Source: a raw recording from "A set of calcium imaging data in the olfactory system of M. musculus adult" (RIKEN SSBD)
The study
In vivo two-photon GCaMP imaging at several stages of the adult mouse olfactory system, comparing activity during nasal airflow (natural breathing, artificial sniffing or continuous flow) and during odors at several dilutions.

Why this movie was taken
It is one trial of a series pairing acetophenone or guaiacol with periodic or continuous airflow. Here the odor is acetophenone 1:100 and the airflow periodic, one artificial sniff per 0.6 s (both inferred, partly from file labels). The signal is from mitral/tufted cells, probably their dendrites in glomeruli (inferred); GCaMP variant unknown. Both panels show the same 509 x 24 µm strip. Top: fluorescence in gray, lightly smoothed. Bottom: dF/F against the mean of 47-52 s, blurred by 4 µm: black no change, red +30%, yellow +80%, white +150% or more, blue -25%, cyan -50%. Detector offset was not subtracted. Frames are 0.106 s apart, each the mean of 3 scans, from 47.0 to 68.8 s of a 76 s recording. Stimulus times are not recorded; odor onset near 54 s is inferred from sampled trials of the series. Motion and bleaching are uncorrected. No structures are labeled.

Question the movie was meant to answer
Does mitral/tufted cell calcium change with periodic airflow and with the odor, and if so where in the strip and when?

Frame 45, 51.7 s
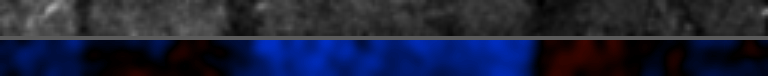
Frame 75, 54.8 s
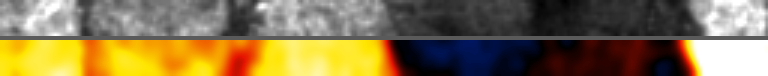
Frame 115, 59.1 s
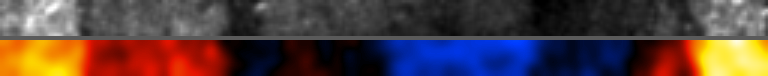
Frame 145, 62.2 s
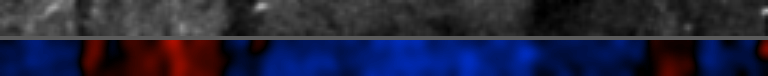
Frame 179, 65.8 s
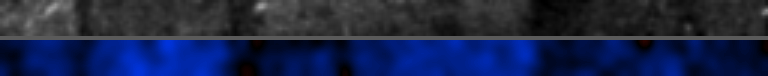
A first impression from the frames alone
One glomerulus-like region reverses from odor excitation to deepening suppression and shifts its sniff phase. Seen: this half does not join the first surge at 54.8 s, is excited at 55.0 s, is below its mean by 56.3 s, and is deepest near 59.4-60.0 s. The notes measure peaks of 23-28%, then a range of -12% to -27%, with a delay of about 0.15 s in the sniff. Inference: a dip, then excitation, then sustained suppression suggests at least two opposing inputs with different time courses, such as weak receptor drive overtaken by lateral inhibition, or airflow drive that the odor removes. The build-up over several sniffs is slow for simple fast inhibition.

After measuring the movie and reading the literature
Odor delays, then suppresses, an airflow-driven glomerulus
In one glomerulus-like patch of one mouse's olfactory bulb that pulses with every puff of air, acetophenone delayed the pulse by about 0.15 s from the first odor sniff, briefly excited the patch, then held it well below its usual level, in both of the two trials examined.

What cannot be settled comes first. These are six trials of one patch, without stimulus traces, axon imaging or drugs, so cause and site are untested, and the probable source paper was not available to read.

The observation holds in 2 of 2 acetophenone periodic trials. The patch spans about 80 um with sharp borders and pulses with each artificial sniff (40% amplitude, timing scatter 4 ms); with continuous airflow the rhythm is nearly absent. When acetophenone arrives, neighbours surge at 54.8 s while this patch misses its expected peak. It peaks 0.15 s late, is excited for two sniffs (+50%, +58%), then sinks to about -45%, its rhythm halved and still late. These gray-panel values are about twice the colour-panel ones. The adjoining patch shifts only about 55 ms, with the step at the border. Averaging three scans, blurring or baseline division would not make that step. Duplicated frames, saturation and lateral motion were excluded; axial motion was not.

The first reader's account needs two changes. The delay is immediate; only the mean falls slowly. And in both acetophenone continuous trials inhibition leads: from a flat baseline the patch drops to -38% and -41% (about 6 SD) as its neighbours light up, then rises to +44% and +23%. The guaiacol continuous trial shows only a weak dip.

Does odor also cut the airflow drive? Possibly. Adding the continuous-flow odor response to the airflow rhythm fails at unit gain under any alignment, but its phase is right with two of three reference regions if it is about twice as large in periodic flow, more than any reference region grows. That rival stays open. Acetophenone also lowers the patch without any rhythm, so lost airflow drive is not the whole story. Published work divides on mechanism: M/T suppression usually mirrors glutamate input, yet survives GABA-B block.

One lead: guaiacol suppressed the patch under periodic flow and excited it under continuous flow, one trial each. Scaled to a neighbour, in-odor levels are closer than baselines but not equal, and that scale comes from display brightness.

Biphasic glomerular responses are known (PMC8059884), as are airflow-driven basal activity and phase displacement by input. What remains, relative to the passages read, is the immediate displacement of an airflow rhythm and its comparison across airflow modes. Iwata et al. 2017, whose title is mechanosensory phase coding, probably covers the phase shift. Axon or glutamate imaging of this glomerulus and repeated guaiacol trials in both flows would decide.

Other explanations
1. Interglomerular inhibition of M/T cells as a contributor, about 45%. For: A, B, C and F are excited at the same moment, and E is suppressed too. PMC8578712: suppression persists under GABA-B block and is lost after APV+NBQX. Against: PMC8059884 finds M/T suppression nearly always mirrored in glutamate input. Untested here.

2. Suppression of sensory input itself (receptor antagonism or adaptation) as a contributor, about 45%. For: rhythm amplitude halves; amplitude 28-30% and +55 ms delay persist more than 6 s after odor. Against: it does not by itself give the excitatory phase. Untested here.

3. Airflow drive unchanged, plus an odor response about twice as large in periodic flow, about 25%. Phase fits with two of three reference regions; the needed gain exceeds that of every reference region. Odor gain with flow mode was not measured independently.

4. First reader's order, weak excitation later overtaken by inhibition, about 15%. The dip comes first in 2 of 2 acetophenone continuous trials and the delay is immediate. The slow decline of the mean could still be a build-up of inhibition.

5. Altered nasal flow when the odor valve opens, about 10%. C keeps its rhythm (26 to 22%) with only a +55 ms shift.

6. Lateral motion or bleed-through, under 5%. Axial motion not tested, but adjacent patches move in opposite directions and the pattern repeats.

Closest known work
Nearest opened: PMC8059884 (passages read). Biphasic (3.5%) and purely suppressive (7.2%) glutamate responses of glomeruli, with M/T calcium suppression mirrored in glutamate. Same: excitation and suppression in one glomerulus over sniffs. Left as new relative to the passages read: an airflow-locked rhythm displaced by 0.15 s from the first odor sniff, compared with continuous flow.

PMC6597857 (passages): inhalation-linked suppression, some to clean air, dependent on ongoing activity; single cells.

PMC8578712 (passages): pharmacology of M/T suppression.

PMC13116878 (passages): airflow-driven, glomerulus-specific basal activity that permits graded decreases to odor; no phase.

PMC7378796 (passages): sniff-locking without odor in axons and M/T cells.

PMC5179112 (passages): optogenetic input causes net shifts of M/T activity across the respiratory cycle.

PMC11908152 (passages): suppressed and suppressed-to-excited M/T glomeruli with concentration.

PMC7335155 (passages): antagonism and inhibitory responses in sensory neurons.

PMC3610170 (passages): awake and anesthetized M/T dynamics; less close.

Iwata et al. 2017: no PMC id, not opened; could remove the remaining novelty.

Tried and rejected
Simple addition at unit gain: predicts a peak at 391-436 ms against 553-568 ms observed for acetophenone, and no alignment rescues it; addition with gain about 2 is not rejected. Half airflow plus odor: amplitude 3-9% against 19-21%. Dip before excitation: clear in 2 of 3 continuous trials, weak in 77. Duplicated frames, saturation, lateral motion: not found. Bleed from C: excluded by the sharp border and differing shifts. Raw brightness between trials: not used, since resting brightness drifts and near-constant saturated fractions suggest per-movie display scaling. Absolute phase between trials: not comparable without stimulus records.

